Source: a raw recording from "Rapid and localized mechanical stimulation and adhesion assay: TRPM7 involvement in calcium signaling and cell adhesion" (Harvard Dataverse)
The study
The authors vibrate the gel beside single human umbilical vein endothelial cells (HUVECs) with a glass probe and record intracellular calcium. One series varies the gel coating; the other compares siRNA against the ion channel TRPM7 with non-targeting siRNA.

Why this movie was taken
It is one of many single-field recordings, here from the TRPM7 siRNA group (siRNA given 2 days earlier; condition read from the file name). The cell sits on fibronectin-coated 20 kPa polyacrylamide at 37 C and expresses the ECFP/YPet Cameleon calcium FRET sensor. Left: DIC. Right: same field, YPet/ECFP ratio (higher means more calcium), log scale: blue <=1.5, cyan 2.0, green 2.7, yellow 3.7, red >=5. Brightness follows sensor fluorescence; colour in dim areas is unreliable. 40x widefield, about 0.4 µm per pixel (inferred). There are 27 unevenly spaced frames over 591 s: frames 1-5 every 30 s (0-120 s), frames 6-18 about 4-18 s apart (236-321 s), then every 30 s. The stimulus falls in the unfilmed gap between frames 5 and 6: the probe was set about 6 µm from the cell edge, vibrated briefly (about 207 Hz) and lifted. Its position is not logged. Fluorescence was smoothed and background-subtracted, without bleach or drift correction.

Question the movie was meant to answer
Does the calcium ratio or the appearance of this TRPM7 siRNA-treated cell differ before and after the stimulus, and if so where and when?

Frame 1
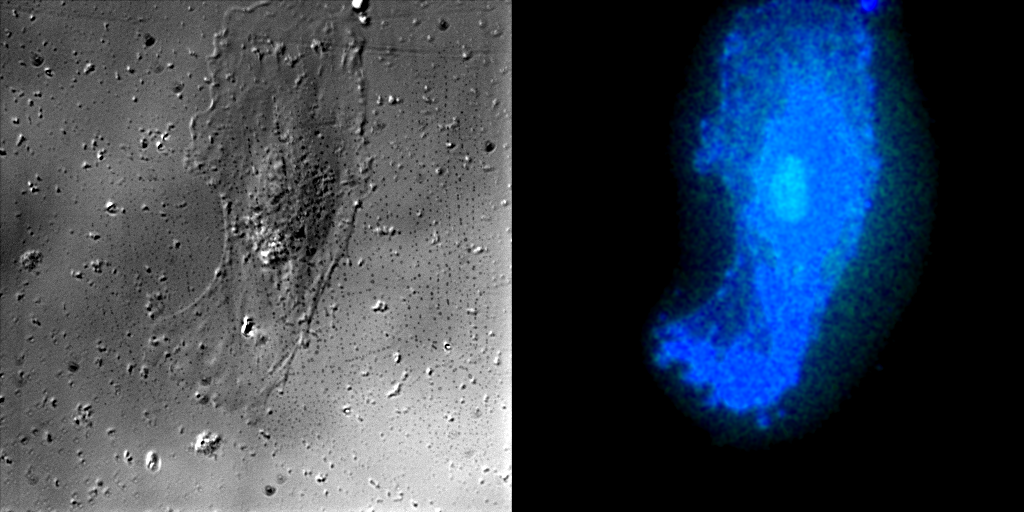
This is a single endothelial cell pulling on a soft fibronectin-coated gel. Integrins link the matrix to contractile actomyosin, so gel vibration should strain the adhesions, cytoskeleton and membrane. Endothelial cells normally hold cytosolic calcium near 100 nM with plasma-membrane and ER pumps; force can raise it by opening cation channels or by IP3-driven release from the ER. TRPM7, a calcium- and magnesium-permeable channel fused to a kinase, is one candidate entry route. siRNA should have reduced it here, though nothing in the frame shows by how much. In Cameleon, calcium-bound calmodulin folds onto its target peptide, increasing energy transfer from ECFP to YPet and raising the ratio.

Before the stimulus, the cell looks well spread and at rest. It has a thick, granular, organelle-rich centre, a thin lamella with an irregular, ruffle-like margin at one end and a flat fan at the other. The smooth concave edge between them suggests tension strung between adhesions, and straight ridges along the opposite flank are probably actin bundles. The ratio is low throughout, about 1.5 to 2, with no hot spot. It is slightly higher in a central oval, probably the nucleus, which may reflect local sensor behaviour or cell thickness rather than more calcium.

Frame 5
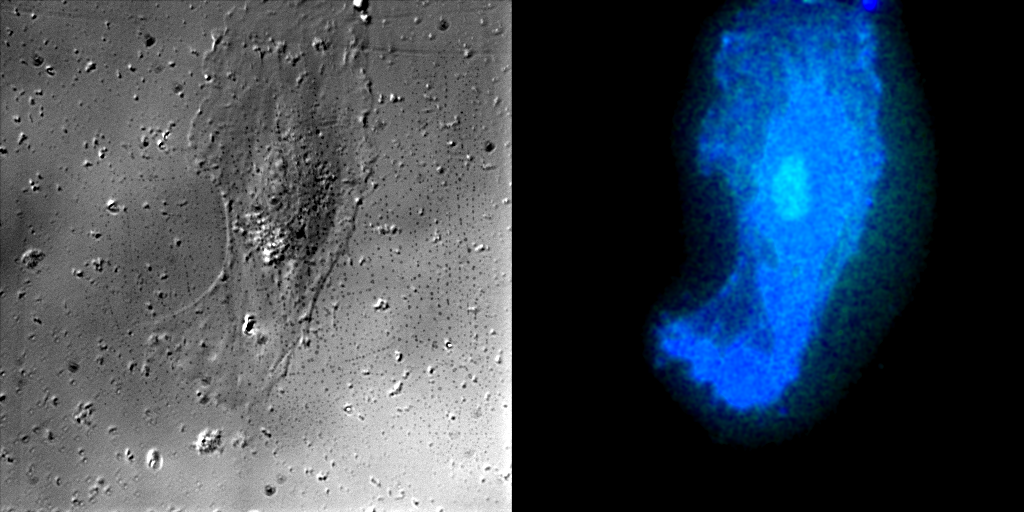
The cell holds its resting calcium balance through the last frame before the stimulus (frame 5, 120 s). Pumps and leaks appear nearly matched, since no local flash, wave or oscillation crosses the cytoplasm. The ratio creeps up smoothly and almost equally everywhere, by about 1 to 2% in two minutes (body 1.74 to 1.77, fan 1.65 to 1.68, nucleus 1.87 to 1.90). That could be a slight calcium rise, but a sensor or background drift shared by the whole cell would look the same, so a later change must clearly exceed it.

The cell is quiet but not static. Its broad lamella edges outward by about 1 to 2 µm along the straighter flank, probably through actin polymerization, while a small sensor-containing tip at the far fan retracts by several micrometres and others fade. The concave edge holds its curve, suggesting steady tension between adhesions. The central oval keeps its shape and its offset over the cytoplasm, which favours a standing nuclear difference over a calcium transient.

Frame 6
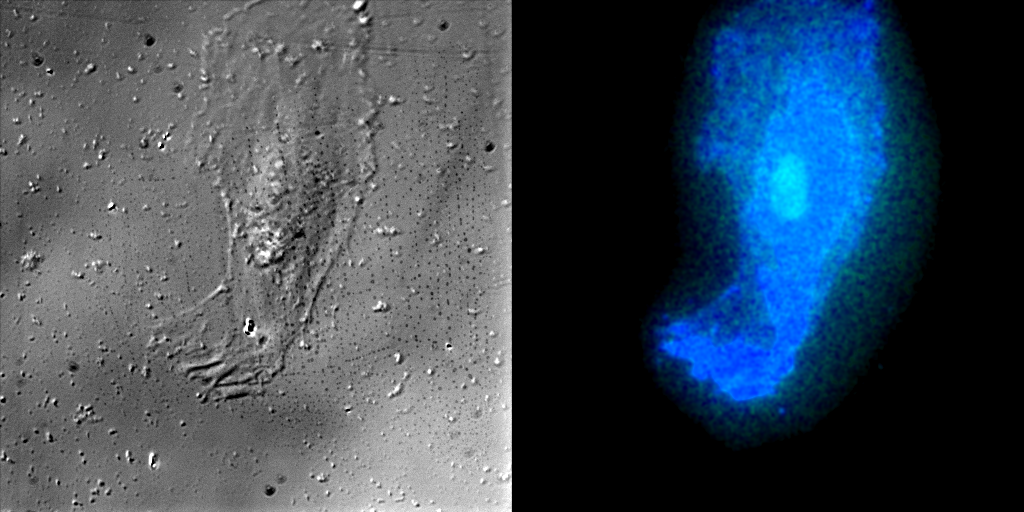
The cell has now been through the stimulus (frame 6, 236 s), and its far fan responds in shape rather than in calcium. The flat sheet has buckled into several coarse folds, most of them running roughly along the outer edge, and its sensor-filled margin sits about 2 to 4 µm further in. Some adhesions there probably slipped or peeled, letting tensed actomyosin recoil. Debris on the gel right beside the fan has returned to its place, so gel left compressed by the probe is a weak explanation; active contraction remains possible. Clumps just beyond the edge have gone, hinting that the probe worked there. The concave edge is no longer a smooth arc: it meets in a sharp corner, with the small node on it about 4 µm nearer the fan, so the cell has redistributed tension along this edge. Away from the fan, the lamella has kept advancing along its flank.

Calcium shows no matching rise. Body, nucleus and fan are all within about 1% of their last values before the stimulus. In two non-targeting siRNA cells from this series, the ratio was still about 14% and 25% up when filming resumed, and earlier work with a similar probe saw a global or local rise in every untreated HUVEC (PMC3203865). A comparable response here would have been obvious, though a faster transient could have passed unfilmed.

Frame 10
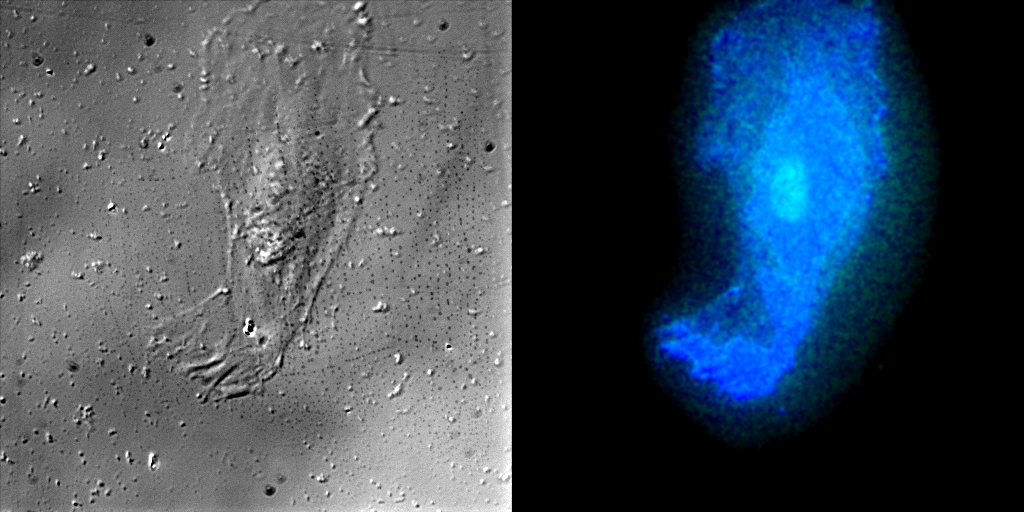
The cell holds low calcium through the first part of the dense post-stimulus sampling (frame 10, 261 s). No wave leaves the folded fan and no oscillation crosses the body; body and fan stay flat to within about half a percent. The fan's thin outer margin flickers up and down between neighbouring frames without spreading inward, which is more likely misalignment of the two sensor images at an edge than calcium entry. Pumps and leaks therefore seem balanced, and the membrane near the folds probably has no large open tear, which would be expected to admit calcium. In two non-targeting cells of this series a raised ratio was still visible 25 s after filming resumed, so a response of that kind is missing here.

The fan does not spring flat. Its finest creases near the margin fade while the coarser folds persist, with faint streaks in its sensor signal as in the first post-stimulus frame. That fits lost or shifted adhesions, perhaps with slow actomyosin shortening, better than a purely elastic dent. The flank ruffles keep changing shape, so actin remodelling continues away from the fan, while the concave edge keeps its new corner.

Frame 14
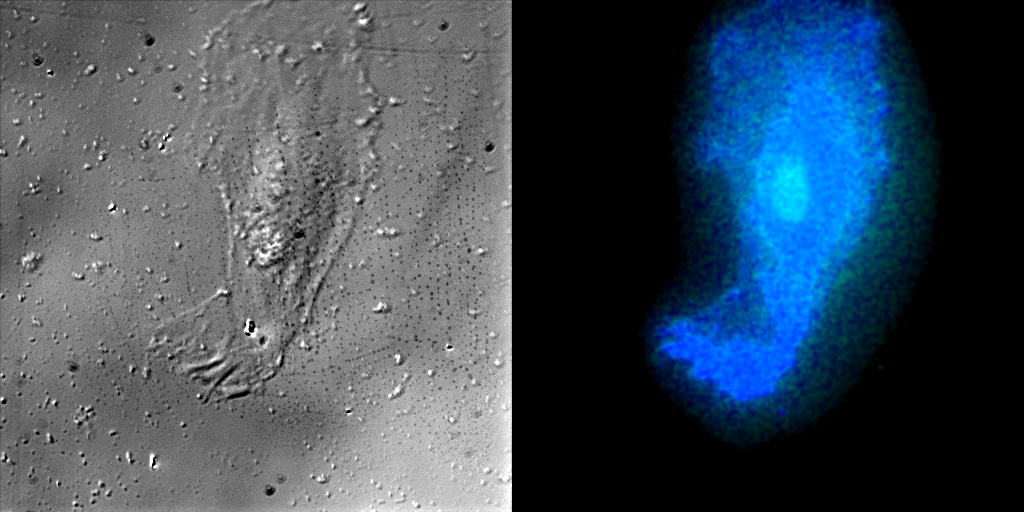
The cell stays in calcium balance through more of the dense post-stimulus sampling (frame 14, 284 s). Body, nucleus and fan remain flat to about 1%, with no wave or oscillation. A thin brighter line along the fan's outer margin came and went without spreading inward, so it is more likely edge misalignment between the two sensor images than calcium entry. If an unfilmed transient had heavily drained the ER, store-operated entry might have left a lasting plateau; none is visible, though a small or rapidly refilled release remains possible.

The fan stays folded, but its margin retracts no further, so the surviving adhesions probably now carry the tension. Without a calcium rise, ongoing calcium-driven contraction is a weak explanation for the folds; adhesion slip or calcium-independent Rho-kinase contraction fits better. Along the flank, small ruffles keep remodelling.

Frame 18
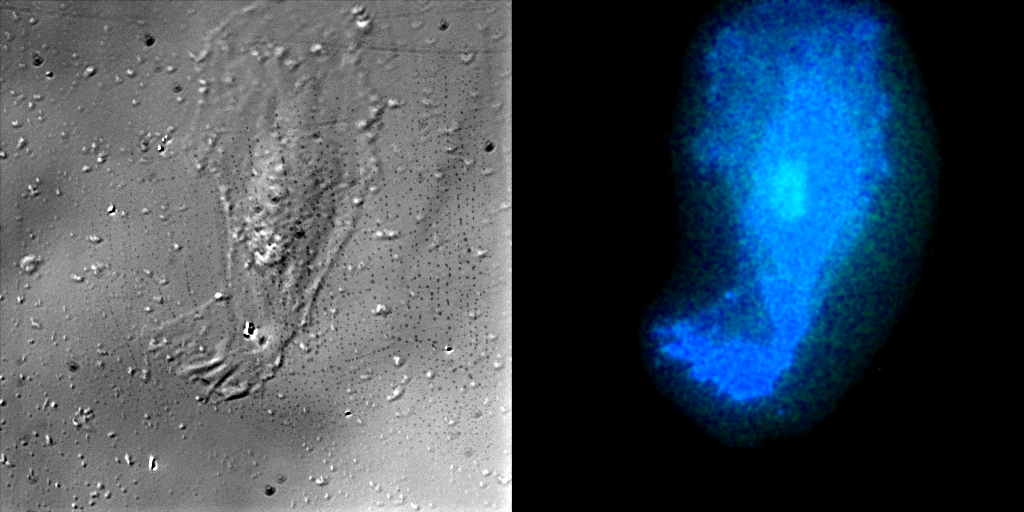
The cell completes the dense post-stimulus sampling without a resolvable calcium response (frame 18, 321 s). Body and fan stay near 1.8 and 1.7, and the nucleus keeps its small offset, flickering without a trend. In other endothelial cells, IP3-driven spikes often repeat over tens of seconds to minutes. The roughly 85 s since filming resumed would therefore probably have caught a fast oscillation, but not a slow one. Pumps could have cleared one early transient within the nearly two-minute gap, so the quiet trace cannot be credited to TRPM7 loss.

The fan remains folded and its sensor-filled margin holds its place, so the surviving adhesions still carry it. Tension has not fully settled, however: the node at the corner of the concave edge has crept about 1 to 2 µm further toward the fan and become a rounder bead, probably as the cable on that side keeps pulling on a yielding attachment. The folds have lost contrast gradually since about 288 s, but debris off the cell blurs with them, so a focus shift is likelier than actomyosin relaxation. The lamella keeps advancing along its flank.

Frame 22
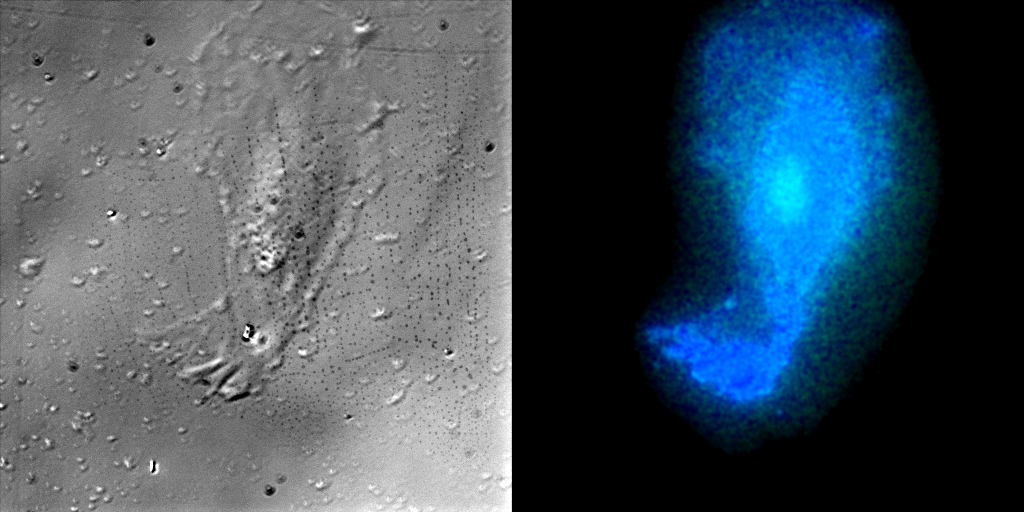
The cell keeps calcium low as sampling returns to 30 s steps (frame 22, 441 s). The ratio is almost flat until 411 s and then edges up by about 1% in the nucleus (to 1.94) and body (to 1.81), while the fan stays at 1.70, with no wave or peak. Worsening focus or sensor drift could produce so small a change. A slight true calcium rise is possible, but the fan's failure to share it argues against delayed entry spreading from the deformed region. This longer watch makes slow, repeated release from the ER less likely, although spikes shorter than the sampling step could be missed.

The fan's folds persist even as debris and the lamella blur, supporting the view that their softening was optical rather than actomyosin relaxation. Two minutes on, the fan has not respread and its sensor-filled margin holds place, but the corner node of the concave edge has slid a further micrometre or so toward it, so the edge is still yielding. At the other end the lamella goes on spreading along its flank, now also lower down beside the cell body, which shows that actin-driven protrusion continues despite the local damage.

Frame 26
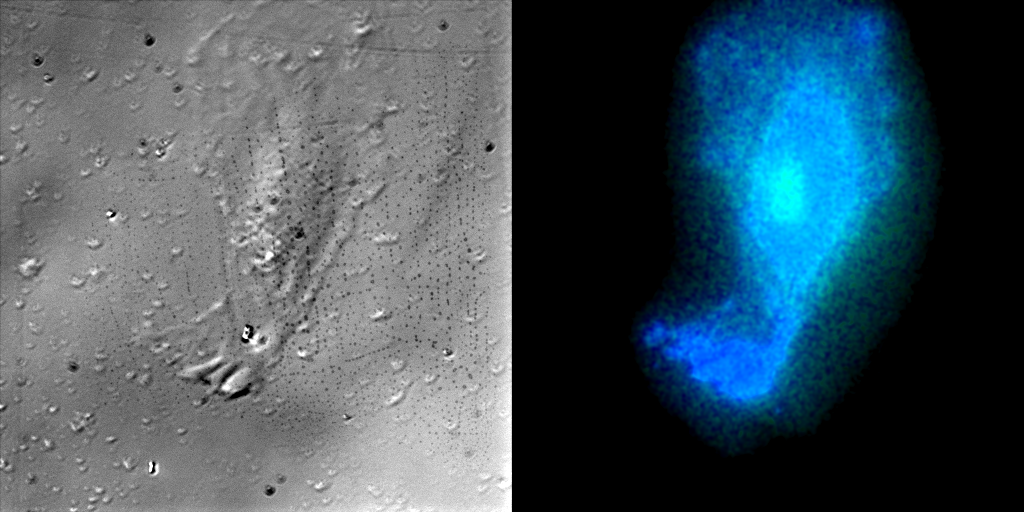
The cell's ratio now climbs in earnest, though without a calcium wave (frame 26, 561 s). Between 441 and 531 s the body creeps up by about 1%, and then nucleus and body rise together by 2 to 3% between 531 and 561 s, several times the usual frame-to-frame flicker. The nucleus reaches 2.01 and the body about 1.87. The thin lamella rises less and the fan least, to 1.73. Bleaching explains this poorly: it should shift all regions by a similar factor, and 13 exposures in 85 s of dense sampling left the nucleus flat. A small real calcium rise in the body is possible, but focus changes and background error could also grade the change with cell thickness. With no front, and the fan lagging, it does not look like entry through the deformed fan, and it cannot be assigned to TRPM7 or to its loss.

The fan remains folded and has not respread, four minutes after frame 18. Its outermost tip has become more rounded, perhaps as a weakly attached process retracts or swells, though blur could contribute. The corner in the concave edge persists and no longer moves. The lasting change is thus mechanical and local, while the opposite lamella keeps a slow advance.

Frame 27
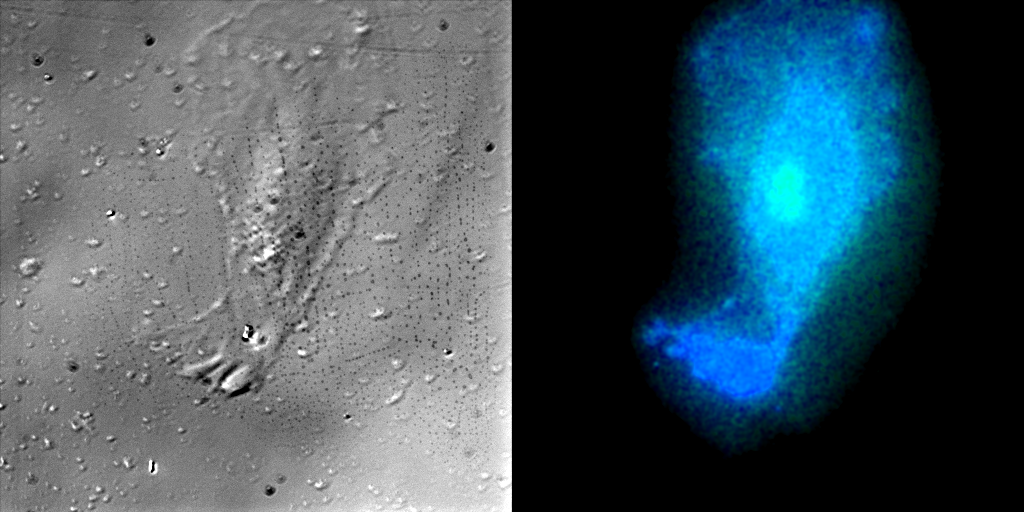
The cell ends the recording at 591 s without a calcium wave or spike. The nucleus edges up again, to about 2.05, while the body gains less than 1% and the fan stays near 1.73. The step is small, but it adds to the late rise that began after about 411 s. Cell edges and folds look slightly crisper here, yet the nuclear ratio does not fall back, which weakens defocus as its main cause. Regional background error or a modest real rise in the body remains possible.

The fan is still folded, its margin has not readvanced, and its far tip remains broken into small rounded lobes, probably weakly anchored processes. The concave edge still bends at its corner, so the cell carries its tension differently than before the stimulus. Across the movie, the stimulus interval is followed by lasting local deformation without a sustained calcium rise, while the lamella advanced along its flank by about 7 µm in all. Two non-targeting cells of this series did show a rise fading over about 50 s, but so did another TRPM7 siRNA cell, so this cell's silence cannot be attributed to knockdown.

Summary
This endothelial cell grips a soft gel through integrin adhesions, which balance contractile actomyosin. Pumps keep cytosolic calcium low; force can raise it through channels such as TRPM7 or ER release. In earlier work with a similar probe, untreated HUVECs responded by calcium entry through stretch-activated channels, which ER release then spread across the cell (PMC3203865).

From 0 to 120 s the cell stayed spread, with a low ratio (1.65 to 1.9), highest over the probable nucleus. At 236 s, the first frame after the stimulus, the far fan had buckled into folds and its margin sat 2 to 4 µm further in, probably through adhesion slip and recoil. The concave edge, a smooth arc until 120 s, now had a sharp corner, so its tension was redistributed.

Through dense sampling to 321 s, no calcium wave or oscillation appeared. The fan stayed folded to 591 s, while the corner crept further toward it until about 441 s. At the other end the lamella advanced about 7 µm along its flank over the whole movie, beginning before the stimulus. After about 411 s the ratio rose by roughly 7% in the nucleus (to 2.05), 5% in the body and 2% in the fan.

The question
Partly. The cell's appearance clearly differs: between 120 and 236 s (frames 5 and 6) the far fan folded and the adjoining concave edge became angular, and both changes last to 591 s.

The calcium ratio does not differ by more than about 1% between frames 5 and 6, and shows no wave or spike in frames 6 to 18. Two non-targeting siRNA cells of the same series were about 14% and 25% above baseline when filming resumed, fading to 2 to 6% within about 50 s, so a response of that kind would have been seen here. A faster transient in the unfilmed gap, up to 116 s, cannot be excluded.

The late rise does not simply continue the earlier drift: the ratio was nearly flat from 236 to 411 s, and most of the rise came after 531 s. Exposure-driven bleaching is unlikely, since the densest imaging left the nucleus flat; focus, background error or a small calcium rise remain. Two other TRPM7 siRNA recordings drift upward even before their stimulus. Another TRPM7 siRNA cell did respond, by about 12%, so this one silent cell does not show what knockdown does.

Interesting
First, the fan's finest creases fade within about 25 s of filming resuming while coarser, partly oblique folds persist. The gel beside it has returned to place, so the folds belong to the cell: the cortex may keep pulling on a partly detached sheet. The change is clear; the cause is uncertain. Imaging paxillin and F-actin with gel beads, with and without a Rho-kinase inhibitor, would separate contraction, adhesion loss and gel deformation.

Second, the concave edge changes from an arc to a corner, and the node there first appears about 4 µm nearer the fan, then creeps 2 to 3 µm further. A slipping adhesion on a tensed actin cable would do this better than a firmly fixed one. I am confident of the shape change and fairly confident of the creep, but not of the adhesion. Paxillin and actin imaging, then laser-cutting the cable beside the corner, would test it.

Third, the late ratio rise is graded from the nucleus and thick body to the thin fan. This could be a small calcium rise, or regional thickness, focus or background effects; I have low confidence in a calcium cause. Unstimulated cells, a calcium-insensitive Cameleon, and end-point calibration with ionomycin and EGTA would distinguish these.

